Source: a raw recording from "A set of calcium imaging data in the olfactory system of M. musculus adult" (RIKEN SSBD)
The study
In vivo two-photon GCaMP imaging of sensory neurons, their axon terminals in glomeruli, and mitral/tufted cells, comparing activity during nasal airflow (natural breathing, artificial sniffing or continuous flow) and during odors at several dilutions.

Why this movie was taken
It is one trial of a series pairing benzaldehyde or valeraldehyde (1:100) with periodic or continuous airflow. Here, by file label, it is benzaldehyde with continuous airflow instead of sniff pulses; the odor itself may be pulsed. The signal is from mitral/tufted cells, inferred to be dendrites in glomeruli; GCaMP variant not recorded. Both panels show the same 509 x 24 µm strip (0.66 µm per pixel). Top: fluorescence, fixed contrast, lightly smoothed. Bottom: dF/F against the mean of 47-52 s, 4 µm blur: black no change, red +30%, yellow +80%, white +150% or more, blue -25%, cyan -50%. 207 frames, 0.106 s apart, each the mean of 3 scans, covering 47.0-68.8 s of a 76 s recording. Odor onset, about 54 s, is only inferred from other trials' timing; offset is unknown. No motion or bleaching correction; detector offset not subtracted. The strip is narrow and no breathing trace is supplied.

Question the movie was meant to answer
Does fluorescence along the strip change around odor delivery under continuous airflow, and if so where, when and in what direction?

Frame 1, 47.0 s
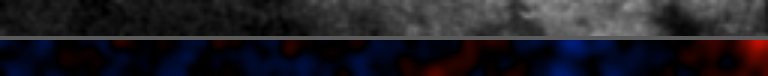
Mitral and tufted cells, the output neurons of the olfactory bulb, probably contribute the GCaMP signal here through apical dendritic tufts packed into glomeruli. In each glomerulus, axons of sensory neurons sharing one odorant receptor release glutamate onto these tufts, while periglomerular and other local interneurons shape the response and can suppress it. Calcium enters the tufts through glutamate receptors and voltage-gated channels, so GCaMP reports synaptic drive and firing, smoothed by the indicator's kinetics. Normally each inhalation delivers odor and also presses mechanically on sensory neurons, which in other work respond to airflow itself; bulbar activity therefore often follows the sniff. Continuous flow removes that imposed rhythm, so the trial asks what benzaldehyde does to the tufts without it.

The tufts are now in their pre-odor state, presumably with ongoing spontaneous and flow-driven activity. Resting fluorescence is textured and much stronger in one half of the strip, probably reflecting denser labelled neuropil, with dark gaps that could be vessels or unlabelled cell bodies. Calcium lies slightly above or below baseline in scattered patches, with no coordinated response. The clearest rise, roughly 30%, sits at the extreme end of the brighter half; one frame cannot separate spontaneous activity there from tissue movement or noise.

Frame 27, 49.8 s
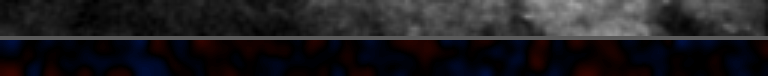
The tufts remain in their pre-odor state, with no lasting change in calcium. The rise at the extreme end of the brighter half was already mostly gone by 47.4 s and did not return at that strength, so it was not a sustained response.

The brightest neuropil patch, about 85 µm wide between two dark gaps and so plausibly one glomerulus (median effective diameter about 78 µm in adult mice, PMC12686850), does tend to brighten and dim as a unit. It is slightly above baseline at 47.4 and 49.3 s, below it at 48.0 and 48.8 s, and close to it now. At 49.3 s the rise largely stops at the patch's borders, while at 48.4 s the adjoining neuropil rises too. Mitral and tufted tufts sharing one glomerulus receive common input and are electrically coupled in other work, so shared spontaneous drive could produce this. Residual respiratory drive or slight focus shifts could as well. These swings, between about 7% below and 11% above baseline averaged over the patch, set the background an odor response must exceed; the other patches stay within about 5%.

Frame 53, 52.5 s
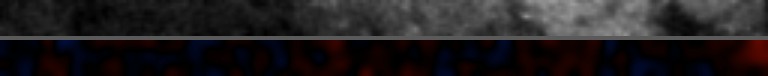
The tufts are still in their pre-odor state, and their calcium fluctuates without settling at a new level. The putative bright glomerulus falls slightly below baseline at 50.2 and 50.7 s, rises at 51.1 s, dips at 51.6 s, rises again at 52.1 s and is at baseline now, every swing within about 6%. At 50.7 s the glomerulus is low while the neuropil beside it is high, whereas at 50.2 and 52.1 s both shift the same way. A uniform brightness change therefore cannot explain everything. Partly independent spontaneous input to neighbouring glomeruli could, but so could a small focus shift, which can brighten one structure and dim another.

The tissue at the extreme end of the brighter half is up again, by about 5-10% and so less than at 47.0 s. This recurrence before the inferred odor onset suggests intermittent local activity or movement at the edge, so a brief rise there later would be weak evidence of an odor response.

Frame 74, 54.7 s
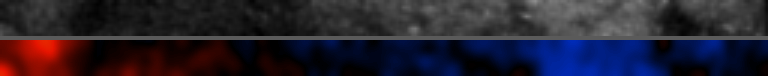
Mitral and tufted tufts now begin to respond to benzaldehyde, and in opposite directions, close to the inferred onset. At the far end of the dim half, calcium stays near baseline through 54.6 s, then jumps by about 20% across about 50 µm by 54.7 s, locally by nearly 30%. Sensory neurons whose receptor binds the odor are probably releasing glutamate there. Low resting fluorescence therefore did not mean absent tufts. The neighbouring dim neuropil rises only slightly.

The putative bright glomerulus instead falls about 13% almost throughout, beyond its earlier swings, with shallower decreases of about 3-5% beside it. A drop below baseline implies ongoing calcium entry that was cut back. Periglomerular or short-axon cell inhibition could do this; so could reduced sensory drive, since in other work suppressed mitral/tufted calcium is nearly always accompanied by reduced glutamate input (PMC8059884). A focus tilt could in principle mimic opposite changes. However, a second benzaldehyde trial with the same airflow opens with the same far-end rise and bright-glomerulus dip, whereas with valeraldehyde the bright glomerulus is strongly excited. Both point to an odor-specific response.

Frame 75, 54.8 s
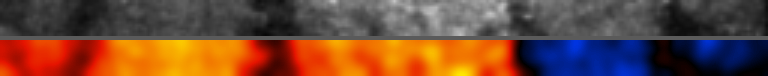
Benzaldehyde now recruits most of the strip's tufts almost together. In about 0.1 s, calcium jumps by more than 50% in a dim patch about 100 µm wide, and by about 50% in the next patch, about 150 µm wide and so perhaps more than one glomerulus. Such speed suggests synchronous glutamate release from many sensory axons. The far-end tufts, which rose first, climb further to about 30%, so neighbouring glomeruli differ in both onset and strength. The percentages understate change in the dimmest tissue, because a constant detector offset is included in its baseline.

The neuropil immediately beside the bright glomerulus, slightly low one frame ago, is now strongly excited, so its small dip was brief or only background fluctuation.

The bright glomerulus stays about 14% down, and the excitation stops sharply at the gap bordering it. That edge favours glomerulus-specific input over a gradual focus tilt. Its drop preceded the strong rise next door, so inhibition, if responsible, was probably triggered by earlier-responding glomeruli, including any outside the strip. Reduced sensory input to it remains the alternative, and GCaMP kinetics leave the order uncertain.

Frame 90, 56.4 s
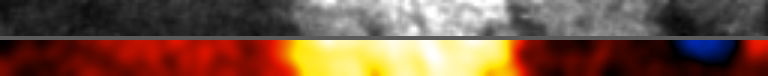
Tufts in neighbouring glomeruli now differ in how long they stay excited and in when they peak. In the 150 µm patch beside the putative bright glomerulus, calcium passes 150% above baseline, the top of the display scale, over much of its area at 55.1-55.2 s. It then pulses: lows of about 95% at 55.6 s and 75% at 56.1 s alternate with highs of about 130% at 55.8 s and 115% now, as if sensory axons keep releasing glutamate in bursts. The 100 µm dim patch peaks at about 80% at 54.9 s, then declines almost smoothly to about 20%. Adaptation, weaker receptor binding or local inhibition could explain this decline; in other work prolonged-odor adaptation is mainly peripheral (PMC4585128).

The bright glomerulus was not held suppressed. It rebounds to about 23% above baseline by 55.2 s, then dips about 5% at 55.6 s and 12% at 56.1 s, high and low nearly together with the strong patch. The far-end tufts do the reverse, peaking at 55.5 and 56.1 s. Landmarks and fine texture hold through these swings, so glomeruli responding at different phases of a repeated stimulus explain them better than movement.

A small area beyond the next gap stays about 10-15% down at its core. Other benzaldehyde trials share this decrease and valeraldehyde trials do not, making it a good candidate for odor-specific suppression.

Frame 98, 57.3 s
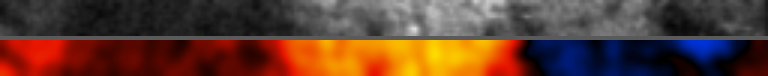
Mitral/tufted tufts in the strong patch remain driven, their calcium rising and falling about every 0.6 s. It falls to about 60% above baseline at 56.7 s, recovers to about 105% by 56.9 s, then falls back to just under 60% now. The bright glomerulus is about 6-11% below baseline around both lows and near it between them. The far-end tufts do the opposite, up about 25% at the lows and only 5% at 57.1 s.

This spacing equals the artificial-sniff interval used in the series' periodic trials, and no such rhythm was present here before odor, so pulsed odor delivery probably sets it. Respiratory focus movement is a poorer explanation: the dark gaps and fine texture hold their places, and breathing should have moved the tissue before odor too. The opposite far-end swing then means those tufts peak about 0.3 s before the strong patch, or half a cycle apart. In other work glomeruli given the same odorant differ in the latency and duration of their glutamate input (PMC8059884).

The current low is a trough between pulses, not evidence that odor drive has ended. The 100 µm dim patch drifts lower, to about 10%. The core beyond the gap stays about 15% down and remains the best suppression candidate.

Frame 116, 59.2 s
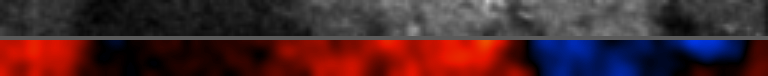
Odor-evoked excitation in the strong patch is now fading from one 0.6 s pulse to the next. Its tufts peak at about 90% above baseline at 57.6 s, 80% at 58.2 s and 70% at 58.7-58.8 s, while successive lows fall from about 50% at 57.4 s through 40% and 30% to 23% now. Because both phases decline, sampling different moments of the swing cannot explain the loss. Sensory adaptation, which other work places mainly in the periphery during prolonged odor (PMC4585128), or growing local inhibition could. The 100 µm dim patch has returned nearly to baseline, so its response ended first.

The far-end tufts swing between about 6% and 26%, brightest when the bright glomerulus is about 10-15% down. Their swings barely shrink while the strong patch fades, so they respond to each pulse with less adaptation and about half a cycle earlier, in keeping with their early rise at 54.7 s. With valeraldehyde the same tufts swing nearly in step with the strong patch. Tissue movement should not change phase with the odor, which favours glomerulus-specific timing.

The core beyond the gap stays about 15% down, more extensively at the lows, so it is still the suppression candidate.

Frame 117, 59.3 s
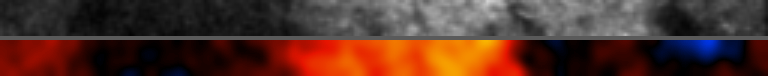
The tufts are on the upswing of the 0.6 s rhythm, probably the response to the next odor pulse. Within 0.1 s the strong patch rises from about 23% to 45% above baseline, the bright glomerulus recovers from about 10% below baseline to slightly above it, and the far-end tufts fall from about 26% to 16%. The strong patch remains under its last high of about 70%, but it may still be climbing, so this frame cannot show whether the fading continues.

The bright glomerulus brightens throughout while its dark and bright spots keep their places, as expected if calcium rises in the same tufts rather than a different tissue depth coming into focus. The simultaneous fall at the far end fits tufts that peaked earlier in the cycle and are now losing calcium between pulses.

The 100 µm dim patch stays near baseline. The area beyond the gap is still about 10-15% down at its core, although less extensively.

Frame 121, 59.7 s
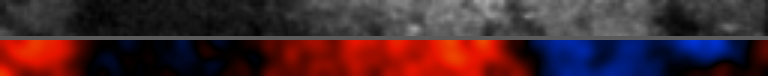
The tufts in the strong patch complete one more cycle of the 0.6 s rhythm, and the excitation is now fading more slowly from pulse to pulse. Their calcium climbs to about 65% above baseline at 59.4 s, just under the last high of about 70%, then falls within about 0.3 s to about 24%, close to the last low. Each new burst of glutamate from sensory axons probably lifts the calcium again, with clearance and GCaMP decay bringing it down between bursts.

The bright glomerulus goes from about 14% above baseline to 10% below as the strong patch falls, while the far-end tufts rise from near baseline to about 27%. The rise above baseline is larger than in the preceding cycles, so this glomerulus alternates between weak excitation and a drop below its resting level. The drop could come from inhibition or from a pause in ongoing sensory input.

The area beyond the gap stays about 10-15% down at its core, shrinking at the high and widening at the low. Its decrease therefore also varies with the pulses.

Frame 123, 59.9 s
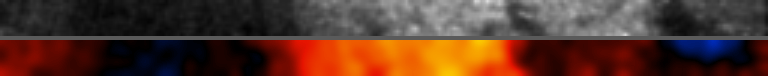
The tufts pass through the low of the 0.6 s rhythm and start the next upswing, about 0.6 s after the previous one. The strong patch stays near 20% above baseline at 59.8 s, then jumps to about 50% in 0.1 s. The last high was about 65%, so the response to each pulse is not obviously fading further, though this swing may not have peaked.

The far-end tufts and bright glomerulus start changing one frame earlier. By 59.8 s the former have eased from about 27% to 21% and the latter has partly recovered; now they are at about 13% and 10% above baseline. The far end is thus already losing calcium before the strong patch gains it, which fits glomeruli locked to one pulse train at different phases. The bright glomerulus recovers slightly ahead of its neighbour.

The 100 µm dim patch stays near baseline. The area beyond the gap remains about 10-15% down at its core, again shrinking on the upswing.

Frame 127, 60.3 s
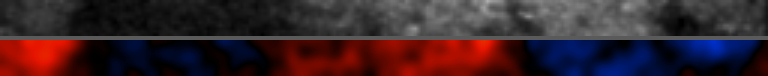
Tufts in the strong patch complete another cycle of the 0.6 s rhythm, and the remaining odor response is now lost more clearly from its lows than its highs. The signal peaks at about 63% above baseline at 60.0 s, nearly matching the previous high of about 65%, then falls through about 30% at 60.2 s to 15% now, below the last low of 20%. The tufts therefore still answer each pulse but clear more of their calcium between pulses, as if a sustained part of the drive has waned while its pulsed part persists.

The far-end tufts jump from about 7% to 23% at 60.2 s, while the bright glomerulus is still near baseline; it reaches about 7% below one frame later. The far end thus leads again, and the order of the downswing recurs, as expected of glomeruli driven at different phases of one pulse train.

The 100 µm dim patch stays at or just below baseline. The area beyond the gap again widens at the low, its core about 15% down.

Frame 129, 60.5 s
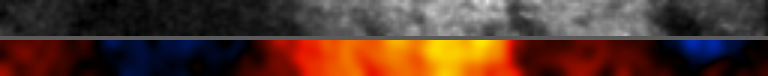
The tufts enter another upswing of the 0.6 s rhythm. The strong patch's signal rises only slightly by 60.4 s, to about 22% above baseline, then jumps to about 52% in the next 0.1 s. That already approaches the last high of about 63% and may not be the peak, so its tufts still answer each pulse strongly.

The far-end tufts and bright glomerulus again move first: by 60.4 s the former have eased from about 24% to 20% and the latter is back near baseline, now about 11% above it. This repeats the order of the previous upswing, so the stagger belongs to the cycle.

The swing in the strong patch is far larger than its fluctuations before odor, which stayed within about 5%. Fresh glutamate release with each odor pulse explains this better than breathing, which would have been present before odor as well.

The 100 µm dim patch sits slightly below baseline, and the area beyond the gap shrinks but keeps its core about 10-15% down.

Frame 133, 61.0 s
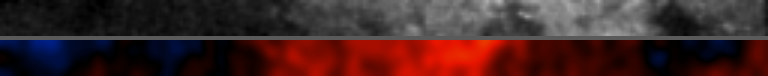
Tufts along the strip depart from the 0.6 s rhythm, probably because the odor pulses have ended. The strong patch reaches its tenth high, about 58% above baseline, at 60.65 s, then declines to about 22% by 61.0 s, somewhat more slowly than after the previous high. The bright glomerulus reaches about 21%, its largest rise since 55.4 s, then eases to about 7% instead of falling below baseline. The far-end tufts, which should have risen first with an eleventh pulse, sink to about 4% below baseline instead.

The other continuous-airflow trials of the series also give ten peaks, the last at 60.4-60.7 s, so a timed delivery of about 6 s fits better than a pause between breaths. The decline then reflects calcium clearance and GCaMP decay after the last burst of input. The growing highs of the bright glomerulus suggest that its excitation strengthened, or its suppression weakened, as delivery went on.

The area beyond the gap returns nearly to baseline as soon as the rhythm stops. A decrease that lasts as long as the odor pulses and ends with them is what odor-evoked suppression predicts, whether by inhibition or by reduced sensory input.

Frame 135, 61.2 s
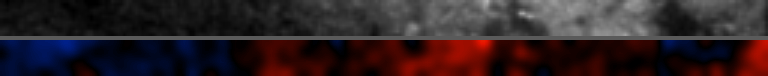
The strong patch's tufts keep losing calcium signal, and the next upswing of the 0.6 s rhythm, due at about 61.1 s, has not appeared. Their signal falls from about 22% to 9% above baseline, with small areas at baseline; the edge by the gap is somewhat higher. Landmarks around the gap hold their places. That supports calcium clearance and GCaMP decay without a new burst of input, as expected once odor pulses stop. The far-end tufts and the strong patch have now both missed their turn, so the whole strip lost its pacemaker together.

The bright glomerulus eases toward baseline. The far-end tufts are about 6% down, and the 100 µm dim patch about 2%, changes that lost ongoing input could explain. The extreme end of the brighter half rises to about 17%, an area that also rose before odor, so this need not be an odor effect.

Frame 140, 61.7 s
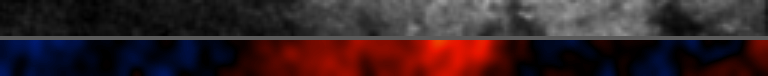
The strong patch's tufts are gaining calcium again, slowly and without the 0.6 s rhythm. Their signal bottoms out at about 8% above baseline at 61.3 s, then climbs over about 0.4 s to about 18%, somewhat more toward the gap bordering the bright glomerulus. Earlier upswings came largely in a 0.1 s jump with opposite changes at the far end. Now the far-end tufts stay about 5% down, and landmarks around the gap barely move.

A gradual rise largely confined to this patch suits renewed, loosely synchronized glutamate release from its sensory axons, perhaps driven by benzaldehyde lingering in the nose. It recurs after the pulses in a second benzaldehyde trial with continuous airflow, whereas valeraldehyde leaves the same patch about 10% below baseline. A chance spontaneous event or a focus offset is therefore unlikely.

The bright glomerulus rises briefly to about 7% at 61.3 s, then settles around baseline, so it does not share the ramp. The 100 µm dim patch remains slightly low.

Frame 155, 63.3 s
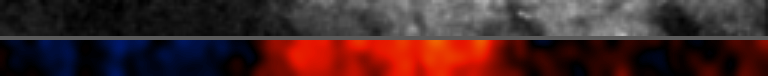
Tufts in the strong patch hold a raised calcium signal for more than a second, then climb further. The patch stays about 18-22% above baseline through 63.0 s, then reaches about 28% now, gaining similarly on both sides. Calcium clearance and GCaMP decay alone should have kept lowering it, so weak continuing glutamate release is plausible, most simply from lingering odor, or local excitation that outlasts it.

The large 0.6 s swings stay absent, which fits an end to pulsed odor delivery. The sustained rise is therefore a separate, unpaced phase of activity rather than more of the same pulsed drive. The far-end tufts and dim patch remain about 3-6% down, so their input has not returned in the same way.

The bright glomerulus dips about 4% at 62.8 s together with the area beyond the gap, then both recover, no more than their pre-odor fluctuations.

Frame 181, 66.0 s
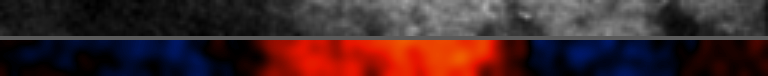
The strong patch's tufts hold a raised calcium level, averaging about 25-30% above baseline, roughly 12 s after the inferred odor onset and 5 s after the last pulse. GCaMP decay alone would have lowered it by now, so weak glutamate release or persistent local excitation probably continues. A second benzaldehyde trial with continuous airflow shows a similar plateau, which a chance focus offset would not reproduce. The half beside the gap stays mostly higher, about 30% against 25%, so the patch may contain two glomeruli with different residual drive, or unevenly driven tufts in one. Its width of about 150 µm, near twice the median glomerular diameter of 78 µm (PMC12686850), fits two.

The bright glomerulus drifts to about 5% below baseline at 65.1 s, recovers at 65.6 s and dips again now, without a matching fall next door. These are no larger than its pre-odor swings, so they need no odor-driven inhibition. The far-end tufts are back within about 1% of baseline, and the dim patch stays about 3% down; uncorrected bleaching could contribute to the latter. The area beyond the gap lies near baseline, so its decrease has not outlasted the pulses.

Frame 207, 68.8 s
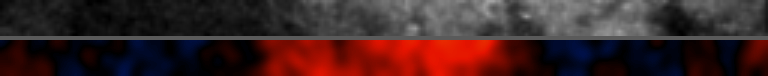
The strong patch's tufts keep a raised calcium level to the end of the movie, nearly 15 s after the inferred odor onset. They average about 22-27% above baseline, slightly below the 66.0 s level, and the side by the gap is still mostly stronger. Weak glutamate release, probably from lingering benzaldehyde, or persistent local excitation continues.

The far-end tufts lie at or just above baseline, and the 100 µm dim patch has recovered most of its slight decrease. Bleaching, suggested at 66.0 s, would not reverse like this, so returning input or slow focus drift fits better. The bright glomerulus fluctuates between about 8% below and 7% above baseline, without lasting suppression.

Calcium therefore does change around odor delivery: a strong, pulsed and fading rise in one patch, a shorter one in its dim neighbour, an oppositely timed rhythm at the far end and a decrease beyond the last gap while the pulses last. The repeat benzaldehyde trial gives the same pattern and valeraldehyde a different one, so odor identity shapes it. Inhibition and reduced sensory input cannot be told apart for the decrease, and no clean-air trial is available to isolate airflow changes during the pulses.

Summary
In each glomerulus, sensory axons sharing one receptor excite mitral/tufted tufts, local interneurons can suppress them, and GCaMP reports the resulting calcium. From 47 to about 54 s, the putative tufts stayed near baseline; the bright glomerulus fluctuated most, within about 10%. At 54.7-54.8 s, near the inferred onset, the far-end tufts rose first, the bright glomerulus dipped about 14%, and calcium then jumped across much of the strip. It passed 150% above baseline, the display limit, over much of a 150 µm patch by 55.1-55.2 s and reached about 80% in its dim neighbour, which was near baseline by 59.2 s. Until 60.7 s the strip followed a 0.6 s rhythm of ten peaks. The strong patch's highs faded from over 140% to about 60%, the bright glomerulus swung nearly in step with it around baseline, and the far-end tufts peaked half a cycle away. The rhythm then stopped, and the strong patch fell to about 8% at 61.3 s, climbed again and stayed about 20-30% above baseline to 68.8 s. Pulsed odor probably paced the rhythm, with sensory drive behind the large rise.

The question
Yes. Compared with 47.0 s, the frame at 56.4 s shows a strong increase in the 150 µm patch, ending sharply at the gap beside the bright glomerulus, and a weaker one in the dim neighbour. The 59.7 s frame shows a trough of the rhythm: the far end is up about 27% while the bright glomerulus is about 10% down. A small area beyond the last gap is about 10-15% down at its core throughout the pulses and recovers by 61.0 s. The frames at 61.2 and 68.8 s show decline, then a modest lasting elevation. A second benzaldehyde trial with continuous airflow repeats all of these, while valeraldehyde strongly excites the bright glomerulus and leaves the strong patch below baseline afterwards. The pattern therefore depends on odor. Odor timing remains inferred, and without clean-air trials the share due to airflow changes during the pulses is unknown.

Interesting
1. A 0.6 s rhythm appears with the odor despite continuous flow and stops after ten peaks. It has the period of the artificial sniffs used in the periodic trials, is absent before odor, and leaves landmarks and fine texture in place, so pulsed odor is much likelier than breathing movement. The far end peaks half a cycle from the strong patch here, but nearly in step with it for valeraldehyde, which suggests odor-specific timing in the same glomerulus. Record odor concentration, nasal pressure and respiration alongside a calcium-insensitive fluorophore, and repeat with clean-air pulses.

2. Adjacent patches differ in strength and duration, one area is suppressed only while benzaldehyde is pulsed, and excitation stops sharply at one gap. Receptor tuning and peripheral adaptation could explain the first (adaptation: PMC4585128). Suppression could be local inhibition or less glutamate input, which other work favours (PMC8059884). I am confident of the differences, but not of their mechanism. Map glomerular borders, image glutamate and calcium together, vary concentration, and block GABA receptors locally.

3. The strong patch nearly returns to baseline at 61.3 s, climbs again, and remains raised nearly 15 s after inferred onset. The repeat trial does the same, but benzaldehyde with periodic airflow, and valeraldehyde, leave this patch below baseline. Lingering benzaldehyde under continuous flow or recurrent excitation could sustain it. My confidence in persistent activity is fairly high. Use longer recordings, measured odor clearance and clean-air controls, and silence sensory axons after odor offset.

